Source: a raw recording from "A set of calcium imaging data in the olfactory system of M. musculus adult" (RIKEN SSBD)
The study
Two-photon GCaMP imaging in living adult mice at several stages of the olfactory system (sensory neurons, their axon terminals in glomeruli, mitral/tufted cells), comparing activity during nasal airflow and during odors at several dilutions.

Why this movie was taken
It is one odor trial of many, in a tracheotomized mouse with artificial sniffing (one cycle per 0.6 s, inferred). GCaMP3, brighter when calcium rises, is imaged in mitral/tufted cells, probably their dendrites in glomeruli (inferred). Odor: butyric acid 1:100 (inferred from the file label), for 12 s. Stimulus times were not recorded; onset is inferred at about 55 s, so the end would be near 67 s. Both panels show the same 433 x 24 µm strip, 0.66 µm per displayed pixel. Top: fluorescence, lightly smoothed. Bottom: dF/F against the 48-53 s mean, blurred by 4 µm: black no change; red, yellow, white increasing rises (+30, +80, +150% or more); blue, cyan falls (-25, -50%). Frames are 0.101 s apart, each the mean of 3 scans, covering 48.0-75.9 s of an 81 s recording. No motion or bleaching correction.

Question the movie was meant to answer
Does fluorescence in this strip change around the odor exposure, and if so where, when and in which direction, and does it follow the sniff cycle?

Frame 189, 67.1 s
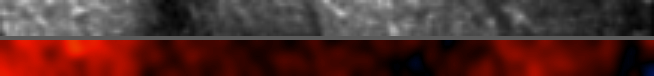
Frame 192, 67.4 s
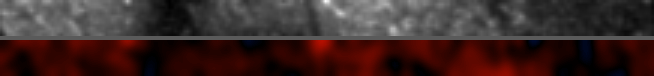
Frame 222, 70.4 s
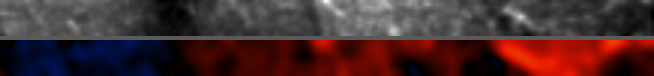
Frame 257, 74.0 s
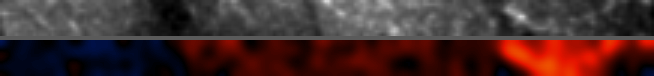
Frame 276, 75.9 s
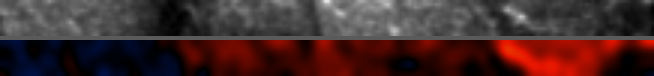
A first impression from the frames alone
After odor, the first glomerulus falls quiet, then builds a sniff rhythm several times stronger than before odor and keeps it to the end. Seen: no strong pulse comes at 67.4 s, and the glomerulus is almost at baseline at 67.9-69.5 s. Pulses then grow sniff by sniff, from about +5% at 68.0 s to +24% at 70.4 s, and still reach about +28-33% at the end, against a few percent (briefly +8-9%) before odor. The second glomerulus, which responded to odor at least as strongly, stays almost without pulses. A decaying odor trace alone should shrink, not grow. Growth needs recovery from adaptation, a rise in excitability or transmitter release, an off-response, or loss of inhibition. The summary reports the same sequence in three repeat trials. The mechanism is inference.

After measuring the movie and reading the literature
After odor, one glomerulus pauses, then pulses more
In 4 of 4 trials from one imaging field, one smell-processing unit of a mouse's olfactory bulb drops to about its pre-odor rhythm for about two seconds after an inferred odor exposure and then pulses with each artificial sniff two to three and a half times more strongly than before odor, while another responding unit stays depressed; leftover odor could explain it and was not tested.

What could not be tested comes first. No blank trial, odor sensor, clean-air purge, dilution series, sensory-axon movie or reference dye was available. The cause is therefore open; the sequence itself is seen, in one glomerulus, in 4 of 4 trials of one field.

A glomerulus is where one class of smell-sensing neurons meets the dendrites of mitral and tufted cells. Two in this strip respond strongly to what is inferred to be butyric acid. When the inferred exposure ends, the first drops within a second to about its pre-odor sniff rhythm (0.76-1.42 times) for about two seconds. It is not silent. Its mean falls below baseline in 3 of 4 trials, not in the main one. Its pulses then grow over several sniffs to 2.4-3.5 times the pre-odor amplitude, 77-86% of the odor-period amplitude. They level off by about 71.5 s and stay until the excerpt ends. Growth over cycles is clear in 3 trials and not significant in _22. The second glomerulus ends below baseline with 0.5-0.7 of its pre-odor rhythm in 4 of 4.

These ratios use absolute amplitudes, with no clipped pixels in the first glomerulus, so display scaling does not produce them. Three-scan averaging and blur could not create opposite changes in the two. In-plane shifts are under 1 px, although fine structure shows slight displacement. The tissue between keeps its rhythm through the gap but is itself 24-37% stronger after odor than before, so some change is shared.

The first reader held that residual odor should shrink, not grow. A sensitive glomerulus recovering from adaptation could respond more while a trace remains. For this: the same pixels respond, onset is one frame earlier in 3 of 4 trials, and the phase after odor lies between odor and most pre-odor values. Against it: the late pulses are large, do not fade for five seconds, and the second glomerulus shows none, though its displayed modulation in odor was larger. The pixel map does not separate the explanations, and pre-odor phase drifts close to post-odor values in 2 of 4 trials.

The near-equal rival is a circuit rebound on airflow input. The nearest paper opened, PMC13066794, reports lasting post-odor activity in mouse glomeruli, mostly inverse to the odor response. The second glomerulus fits; the first, excited in both periods, does not. What remains new is a dip followed by growing, sniff-locked pulses in one glomerulus. I give residual odor about 45%, rebound 40%, an unrecorded delivery event 10%.

Deciding tests: odor sensor at the nostril, purge at offset, airflow stopped after odor, lower dilutions, and sensory-axon imaging of the same glomerulus.

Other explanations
1. Circuit rebound or gain change on ordinary airflow-driven input, about 40%. For: the rhythm exists in G1 before odor; post phase is near the airflow rhythm of mid and close to late pre-odor phase in 2 of 4 trials; mean dips below baseline first in 3 of 4; G2 is depressed at the same time in 4 of 4; mid rhythm also rises 24-37% in 4 of 4; OFF and rebound responses are published. Against: post phase is earlier than most pre-odor values; G1 was excited, not inhibited, by odor, and published mouse OFF activity is mostly the inverse of ON.
2. Unrecorded delivery event near 69.5 s (valve, purge, flow), about 10%. For: no stimulus record; timing repeats in 4 of 4. Against: growth spreads over several sniffs and mid has no matching step.
3. Axial motion, hemodynamics or display, about 3%. For: small displacement, no reference dye. Against: threefold rise in G1 while G2 falls, within G1's odor-responsive pixels.
4. Stronger airflow after odor, about 2% as the whole cause. For: mid rhythm is 24-37% larger than pre. Against: it was already as large during odor (post/odor 0.86-0.98), and G2 falls.

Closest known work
Nearest opened: PMC13066794 (passages). Mitral/tufted glomerular imaging in mice; post-odor activity is odor-specific, lasts tens of seconds, is anticorrelated with the odor response; release of inhibition proposed. Same: lasting post-odor change in glomerular dendrites; G2 (excited, then depressed) fits. Left as new, in 1 glomerulus over 4 trials: excited in both periods with a two-second dip between, and the late activity is locked to a fixed artificial sniff and grows over several cycles. The passages read do not show this; the whole paper was not read.
PMC6597857 (passages): artificial inhalation; small transients just after odor ascribed to incomplete clearance. Differs: small and immediate.
PMC3578271 (passages): OFF responses in 3% of juxtaglomerular cells and 2% of 91 glomerular regions; rebound firing in 4 of 7 odor-inhibited cells. Differs: no growing rhythm.
PMC4585128 (passages): 30 s odor reduces later glomerular responses for minutes, ascribed to sensory-neuron adaptation. Opposite direction.
PMC9352350 (passages): glomeruli responding to acids at 100-1000 times lower concentration than to related aldehydes and esters. No post-odor result found.
PMC3610170 (passages): apparent offset responses from sniff bursts; excluded here if sniffing is artificial as inferred.
PMC5719977 (opened): no matching passage.
Patterson, Lagier and Carleton 2013, odor afterimage: recalled only, not found.

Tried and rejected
Sniffing stopped in the gap: rejected, mid gap/pre 0.91-1.16. Complete silence of G1 in the gap: rejected, gap/pre 0.76-1.42. Growth to the end: rejected, plateau. Clipping or unknown black level making the ratio: rejected, absolute amplitudes, no clipped G1 pixels. Lateral motion as the cause: rejected. Duplicate frames: none. Frame averaging: each frame is 3 scans over 0.1 s, about 6 frames per sniff, so it can blunt pulses but cannot create a rhythm that grows in G1 and shrinks in G2. The 4 µm blur is far smaller than the G1-G2 distance. Excerpting: the movie ends at 75.9 s, so duration is unknown, and nothing before 48 s is seen, so the pre-odor state could be unusual. Dark strip as no-signal control: discarded; it lies beside G2 near display black and gave inflated amplitudes.

